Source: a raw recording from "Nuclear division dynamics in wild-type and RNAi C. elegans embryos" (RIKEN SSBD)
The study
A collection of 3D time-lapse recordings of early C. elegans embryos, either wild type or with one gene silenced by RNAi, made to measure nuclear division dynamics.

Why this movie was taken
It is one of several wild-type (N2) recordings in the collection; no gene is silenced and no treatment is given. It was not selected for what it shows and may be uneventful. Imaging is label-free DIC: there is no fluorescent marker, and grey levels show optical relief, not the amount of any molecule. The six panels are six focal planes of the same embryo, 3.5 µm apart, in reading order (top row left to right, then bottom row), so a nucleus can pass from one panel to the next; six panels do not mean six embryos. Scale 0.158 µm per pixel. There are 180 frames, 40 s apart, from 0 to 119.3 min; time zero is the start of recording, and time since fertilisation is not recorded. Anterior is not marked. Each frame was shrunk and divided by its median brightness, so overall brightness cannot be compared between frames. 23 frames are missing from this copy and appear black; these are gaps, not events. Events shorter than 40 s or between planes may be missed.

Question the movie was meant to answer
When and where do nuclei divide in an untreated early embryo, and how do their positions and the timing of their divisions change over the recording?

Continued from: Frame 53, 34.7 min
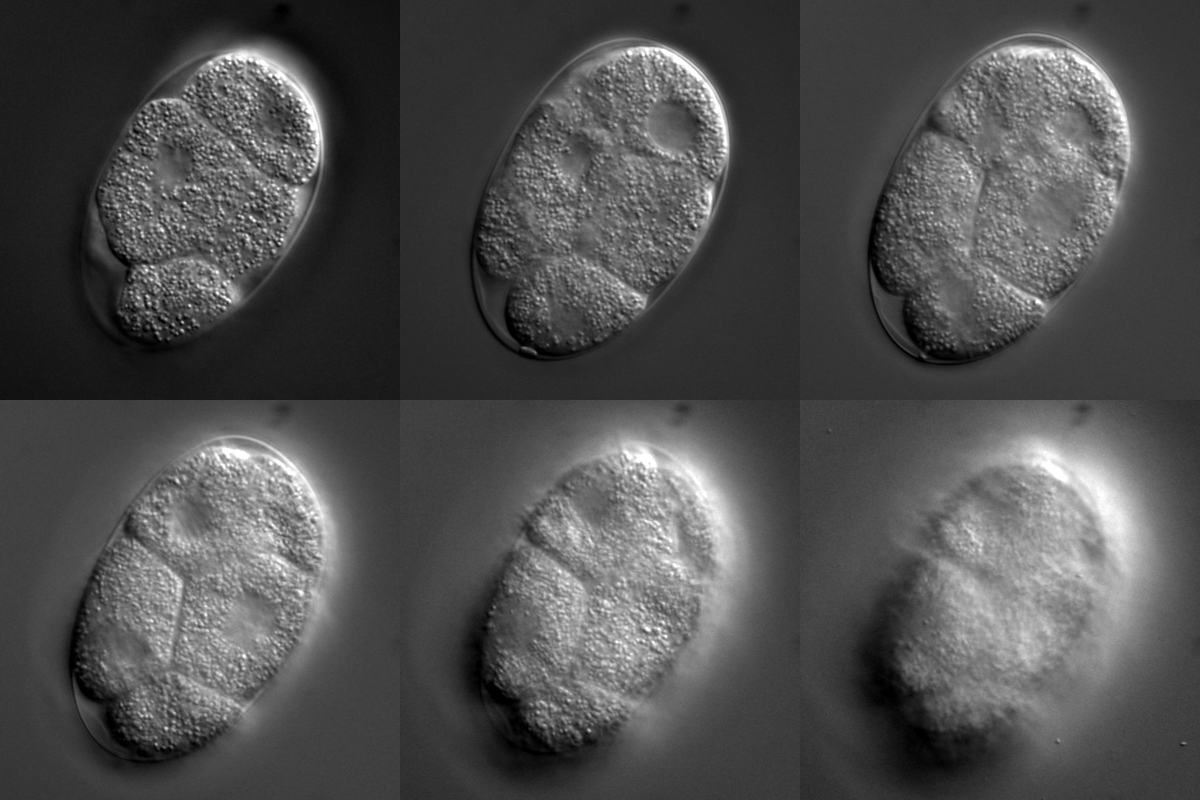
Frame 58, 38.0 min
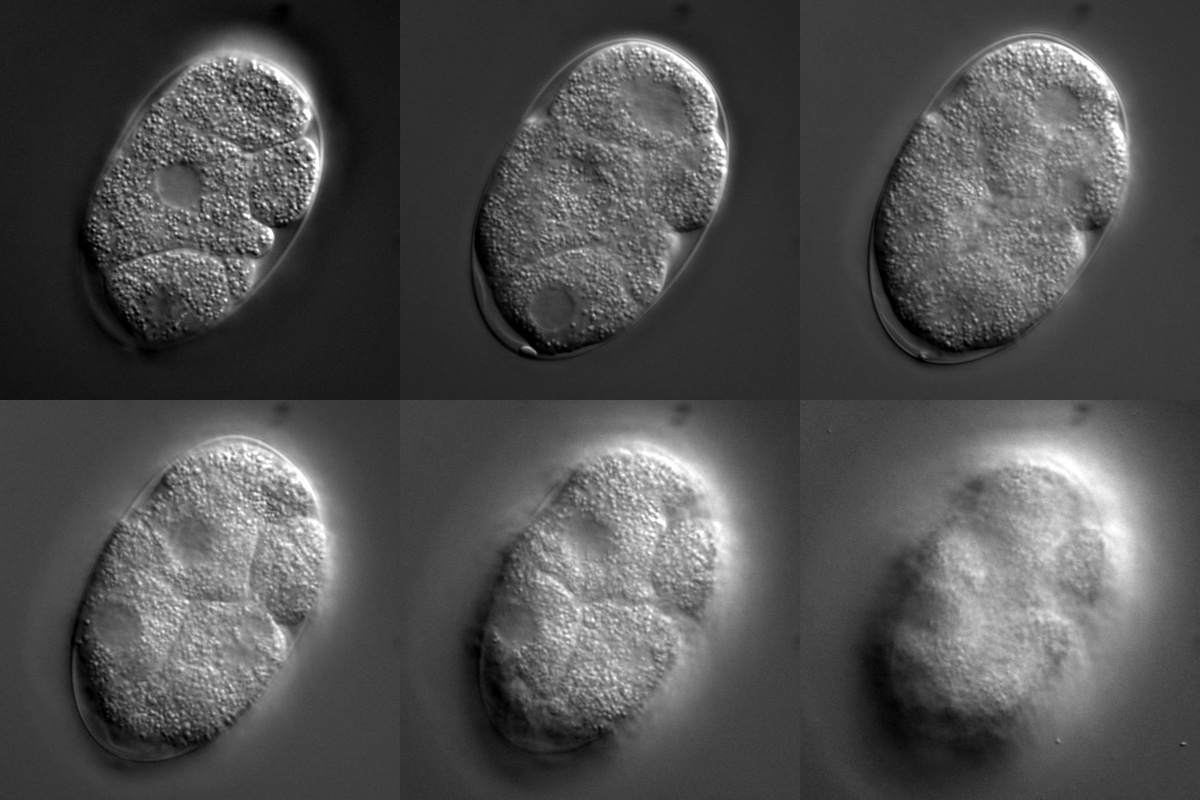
EMS has divided along the anterior-posterior axis, forming MS next to ABal and ABar and E next to P2, so the embryo is reaching seven cells. Its softened nuclear area began to shrink from about 35.3 min and was a small, elongated remnant by 36.7 min, so envelope breakdown probably fell near 35 min, about 5 min after ABa and ABp. A ventral notch appeared by 37.3 min and has deepened; that delay from breakdown to furrow, a little over 2 min, resembles AB's and P1's. Boundaries now outline MS and E in the deeper planes, with granule-poor patches that may be reforming nuclei, but final separation is not established. In other work, P2's Wnt and MES-1/SRC-1 signals orient this spindle and specify E as the gut founder [PMC11030239]; only the orientation is visible here.

P2 is now entering mitosis behind EMS. Its nucleus stayed large and crisp through 36.7 min, turned oval and hazy at 37.3 min, and has now lost its outline, about 3 min after EMS's. P2 has also spread across the posterior pole, closing its dorsal notch, probably as neighbours repacked. The AB granddaughters keep intact, enlarged interphase nuclei.

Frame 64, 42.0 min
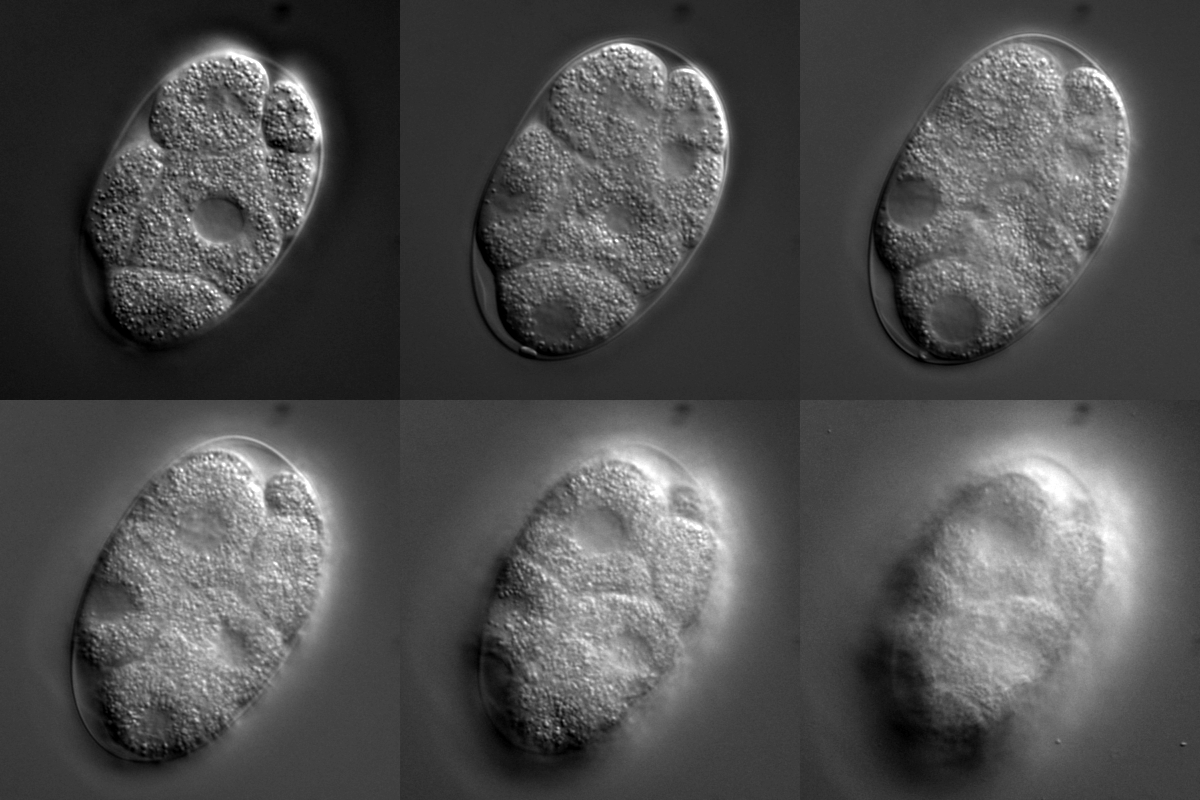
P2 has divided unequally into a larger C at the posterior pole and a smaller P3 on its ventral side beside E, giving the eight-cell embryo. The hazy area left by P2's nucleus had become a smooth, elongated zone by 39.3-40.0 min, consistent with a spindle. A cleft was cutting in by 40.7 min, about 3.4 min after EMS furrowed and nearly 3 min after P2's nucleus lost its outline, and by 42.0 min P3 is a distinct rounded cell. C and P3 have only indistinct granule-poor patches, so their nuclei are probably still reforming. In other work, polarity reversal in P2 keeps P3, the germline precursor, touching E.

E and MS now show nuclei on either side of their boundary, supporting completed EMS division.

The AB granddaughters remain in interphase or prophase but are rearranging. ABpl's nucleus moved ventrally and anteriorly at roughly 1.5-2 µm per minute, fastest after 40.7 min, while ABar rose along the dorsal side toward the left, its nucleus shifting about one plane. Chiral cortical flow and repacking after P2's division are plausible causes, though a partial roll of the embryo could contribute.

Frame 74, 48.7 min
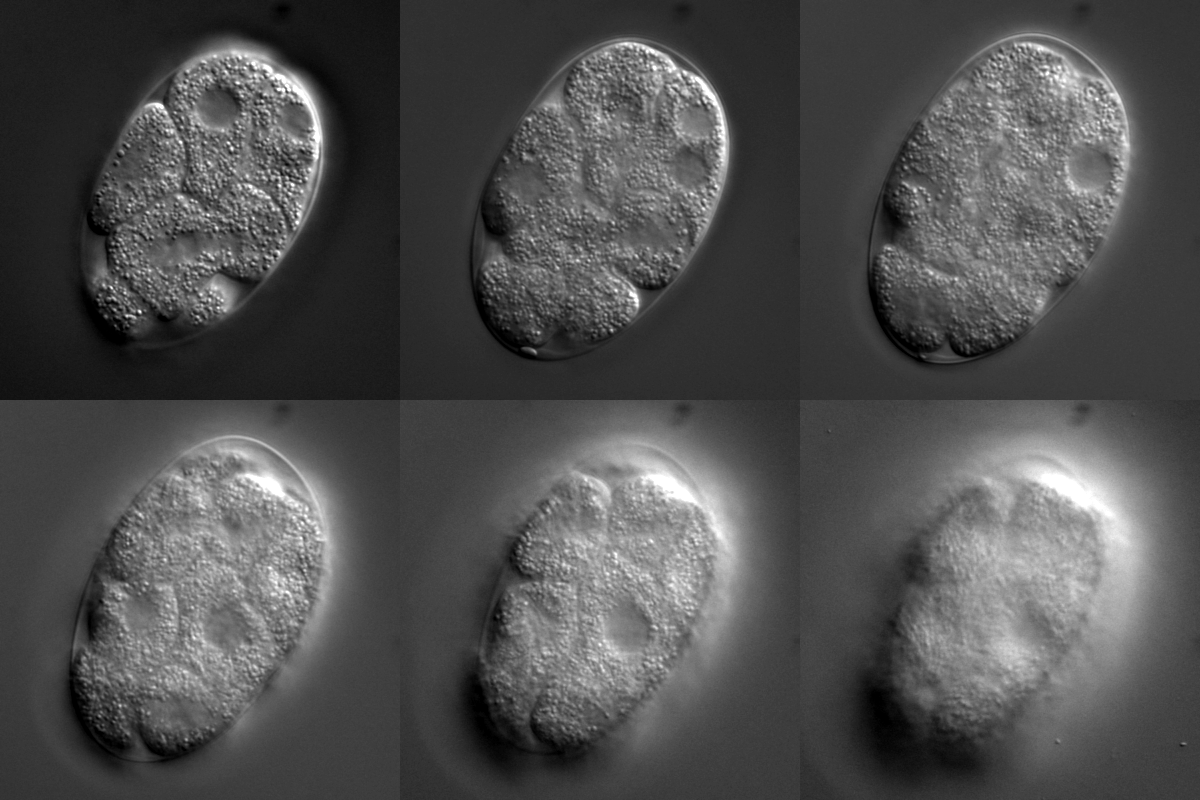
The four AB granddaughters have entered mitosis almost together, taking the embryo from eight cells toward twelve. Their nuclei stayed round until about 45.3 min, while ABpl continued toward the anterior and ventral side. By 46.7 min ABpl's nucleus was a diffuse patch and those of ABal and ABpr were losing their outlines, so envelope breakdown probably falls near 46 min, roughly 16 min after ABa and ABp.

ABpl now holds an elongated, granule-poor band, probably an anaphase or telophase spindle. ABal is furrowed at the anterior pole, with two lobes separating, and a notch cuts ABar's dorsal side. A cleft in the deepest planes is probably ABpr's furrow. Completed cytokinesis is not established in any of them.

MS, E, C and P3 keep intact nuclei; those of C and P3 have become clear and round. In other work, lineage-specific cell-cycle timing separates these divisions. C has also extended anteriorly between the dividing AB cells, probably squeezed as they reshape inside the shell.

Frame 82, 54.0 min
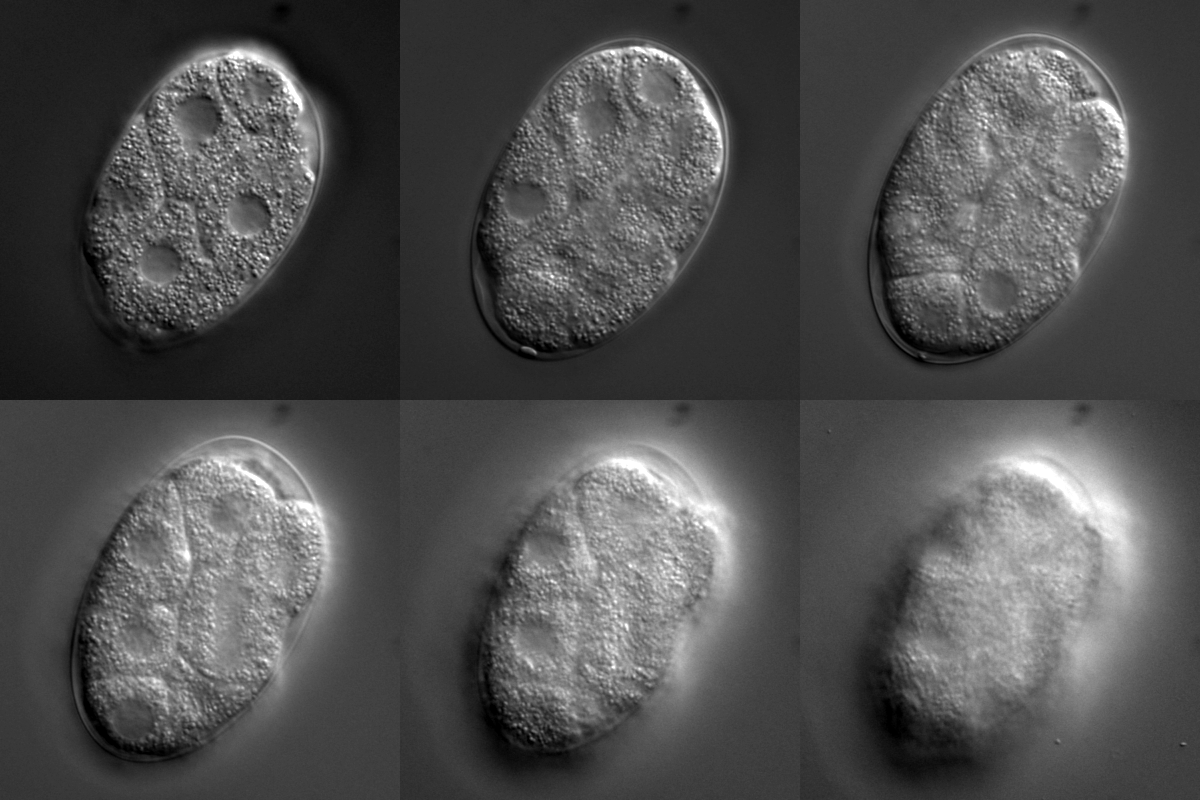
The four AB granddaughters have completed cytokinesis, giving the twelve-cell embryo, and MS is already leading the next divisions. ABpl's two daughters had clear, round nuclei by 51.3 min. Paired nuclei in the deeper planes, separated by sharp boundaries, support completion in ABal, ABar and ABpr too. The eight AB cells now keep intact interphase nuclei that have enlarged. They have also flattened against one another, closing the clefts left by mitotic rounding, probably as cortical tension fell and adhesion extended their contacts.

MS kept a round nuclear area through about 53.3 min, but at 54.0 min a smooth band elongated along the anterior-posterior axis replaces it, consistent with a spindle near metaphase or early anaphase. That places envelope breakdown roughly 7 min after the AB cells'; no furrow is visible. E has bulged into a rounded cell on the ventral side and its nuclear outline has softened, so it is probably entering mitosis close behind MS. C and P3 still have intact nuclei, fitting slower cycles in the P-derived cells.

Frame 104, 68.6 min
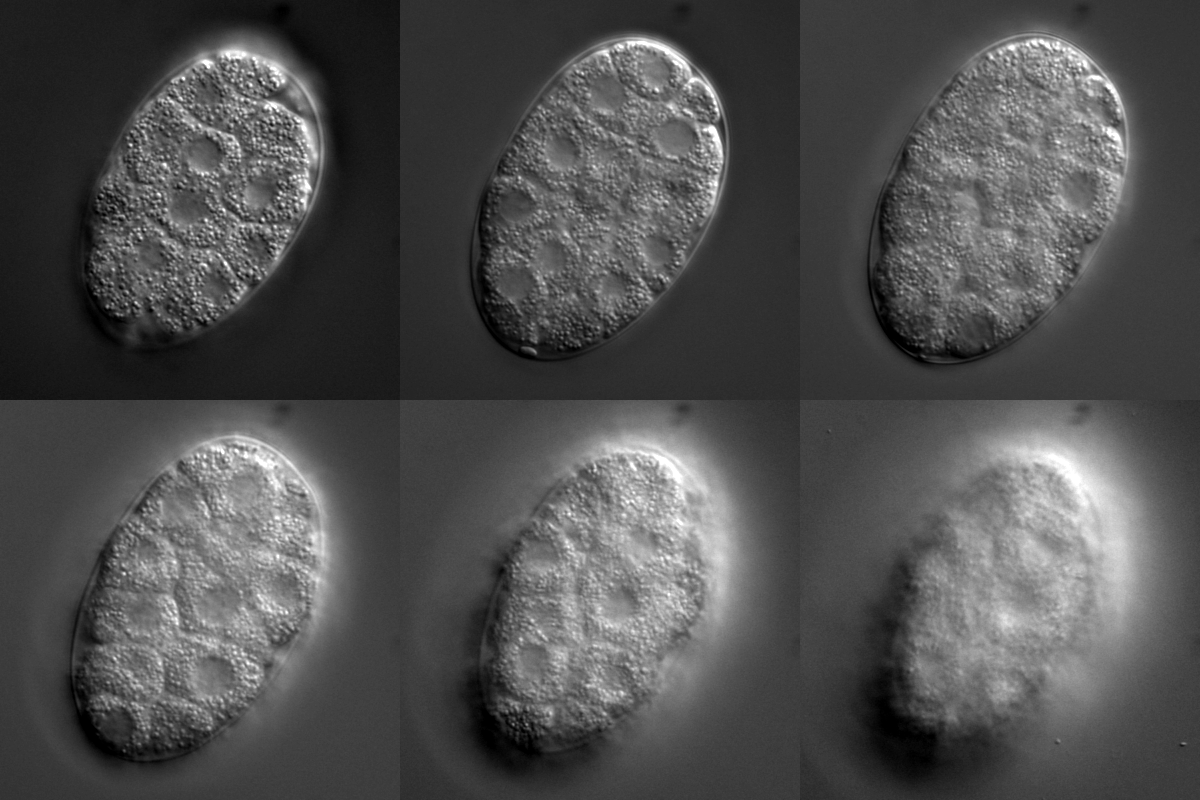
The embryo has gone from twelve cells to twenty-four through staggered, lineage-specific divisions. MS was split by 56.7 min, when a cleft also cut into E, confirming that E followed closely. C's round nucleus gave way to an elongated clear zone by 58.7 min, and its daughters were separated by a deep cleft at 61.3 min.

P3 followed C by about 5-6 min. Its nuclear area swelled and blurred at about 62.6-63.3 min, then elongated, and between 65.3 and 66.6 min a cleft cut a small ventral cell from a larger posterior one. By position beside Ep the small cell is probably P4, the germline precursor, and the larger one D, whose nucleus was round again by about 68 min.

The eight AB cells kept large nuclei through 61.3 min. By 64.0 min several had lost them, elongated and notched their outlines, so envelope breakdown probably fell near 62-63 min, about 16 min after their parents'. Many smaller round nuclei and new boundaries now indicate roughly sixteen AB cells. Relaxation after mitosis and adhesion probably closed the clefts and much of the posterior gap.

Nuclei I assign to Ea and Ep stay intact near the ventral surface, fitting a longer cycle; in other work, E's daughters are the first cells with a gap phase [PMC4309120]. Ingression is not evident.

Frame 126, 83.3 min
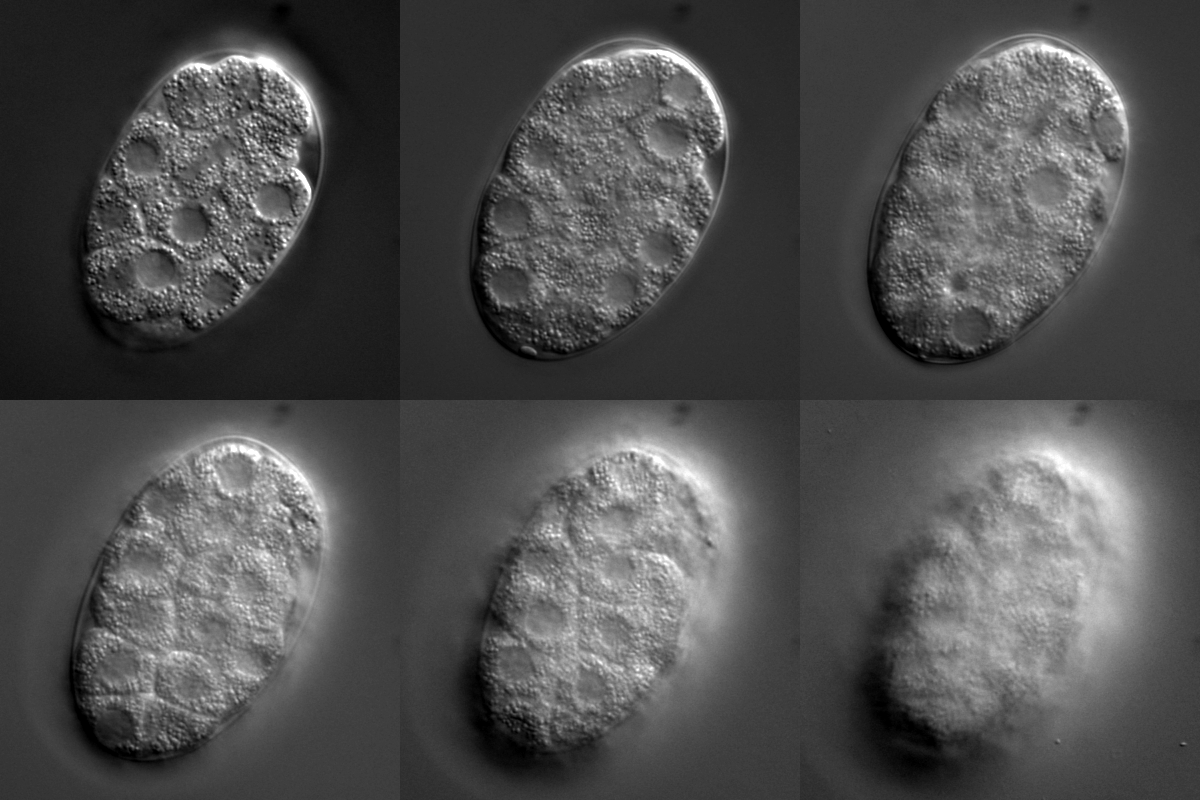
The embryo is past the 24-cell stage, with MS and C descendants on separate schedules while most AB cells remain in interphase. By 73.3 min, two neighbouring deep cells, probably MSa and MSp, had exchanged round nuclei for broad granule-free zones with sharp borders, about 20 min after MS entered mitosis. Smaller nuclei and extra boundaries there by 83.3 min fit four MS cells.

Since 80.6 min, cells in the posterior dorsal region have lost their nuclear outlines, leaving diffuse, elongated clear areas. They are probably Ca and Cp entering mitosis, although posterior AB cells are not excluded.

The nuclei I assign to Ea and Ep remain large and intact. The more anterior one has moved steadily inward by about 3-4 µm since about 77 min, as the ventral surface beside it indented, which suggests that gastrulation is starting. In other work it begins at the 26-cell stage, when apical myosin enriches in Ea and Ep and they internalise by apical constriction [PMC10081768]; rounding of neighbours could also make this cleft. The small, densely granular cell I assign to P4 borders the cleft.

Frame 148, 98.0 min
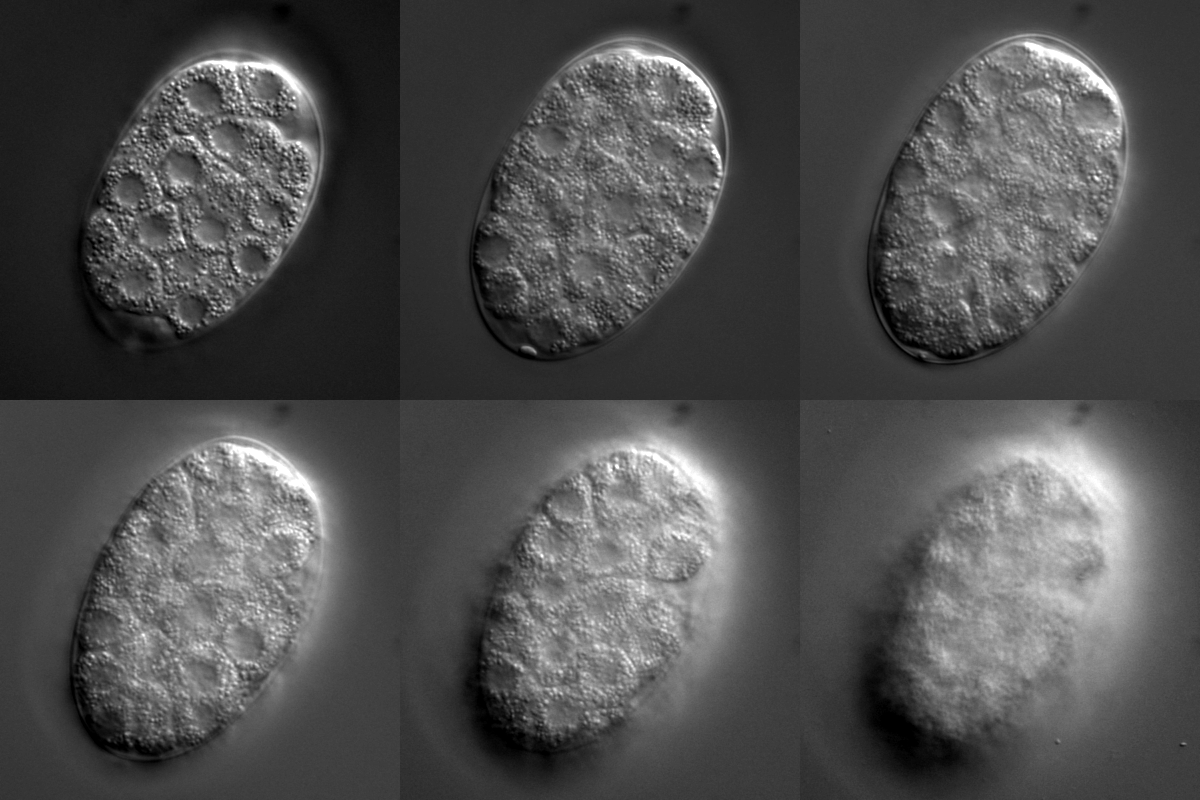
Most AB cells have passed through another nearly synchronous mitosis, taking the lineage from about 16 toward 32 cells and the embryo probably past 40. The most anterior cells led: one on the left surface had a blurred nucleus at 86.6 min, an elongated clear zone at 87.3-88.0 min and a deep cleft at 89.3 min, and several deeper anterior cells already held only clear zones at 88.0 min. Other left-surface nuclei persisted until about 88 min. New boundaries spread by 90.6 min, and from 93.3 min more numerous, smaller nuclei filled the surface. Envelope breakdown thus probably fell near 86-89 min, about 25 min after the previous round, as the AB cycle lengthens and cells shrink without growing.

Paired nuclei on the dorsal side at 88.0 min fit completed division of Ca and Cp, though AB cells are not excluded.

The presumed Ea and Ep nuclei lie inside the embryo, the second having followed the first inward after about 85 min. They stayed large through 93.3 min but have since lost clear outlines, probably entering mitosis about 40 min after E did. The ventral cleft has narrowed, supporting ingression. A distinct rounded cell beside it is probably P4, which shifted about one plane deeper, toward the right, around 84-87 min.

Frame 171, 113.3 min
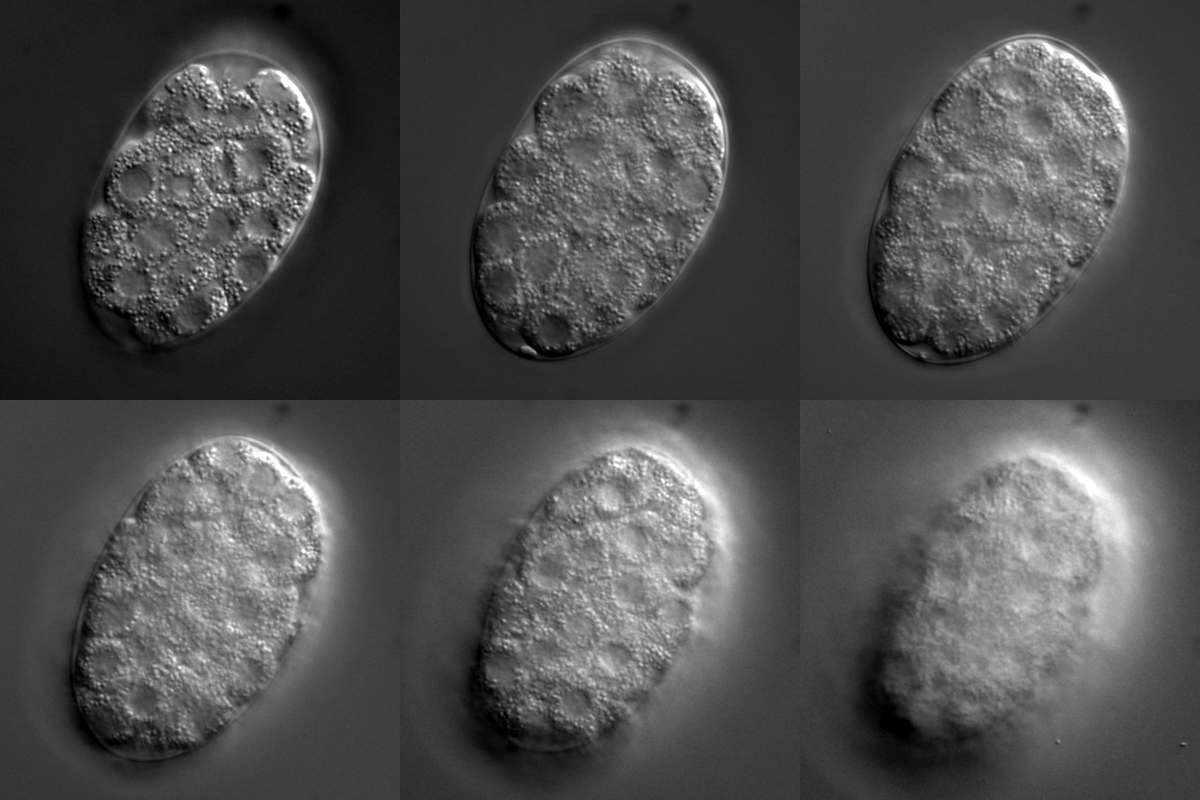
After a quiet interphase, the embryo has begun another round of mitosis, led by a few cells near the posterior pole and along the dorsal side. Most superficial nuclei stayed round through 108.0 min. The first to go, on the left surface, had become an elongated clear zone by 110.0 min and a narrow band, probably an anaphase spindle, at 110.6 min; two small nuclei took its place by 112.0-113.3 min. The ventral one lies against a straight boundary, beyond which a neighbour keeps an intact nucleus.

A posterior dorsal cell followed: its nucleus blurred by 110.6-111.3 min, stretched into a band by 112.0 min, and a furrow opened from 112.6 min. The cell beside it at the pole has since lost its nuclear outline and rounded apart. Position and the roughly 28 min since the presumed Ca and Cp divisions fit C granddaughters for some of these cells, but early AB cells are equally possible. From 112.6 min several AB nuclei on the left surface have begun to blur as well, so the wider AB wave is probably starting.

Paired interior nuclei fit division of Ea and Ep into four E cells, though MS cells are not excluded. The ventral cleft has shrunk further, consistent with neighbours covering ingressed cells. P4 and D can no longer be followed with confidence.

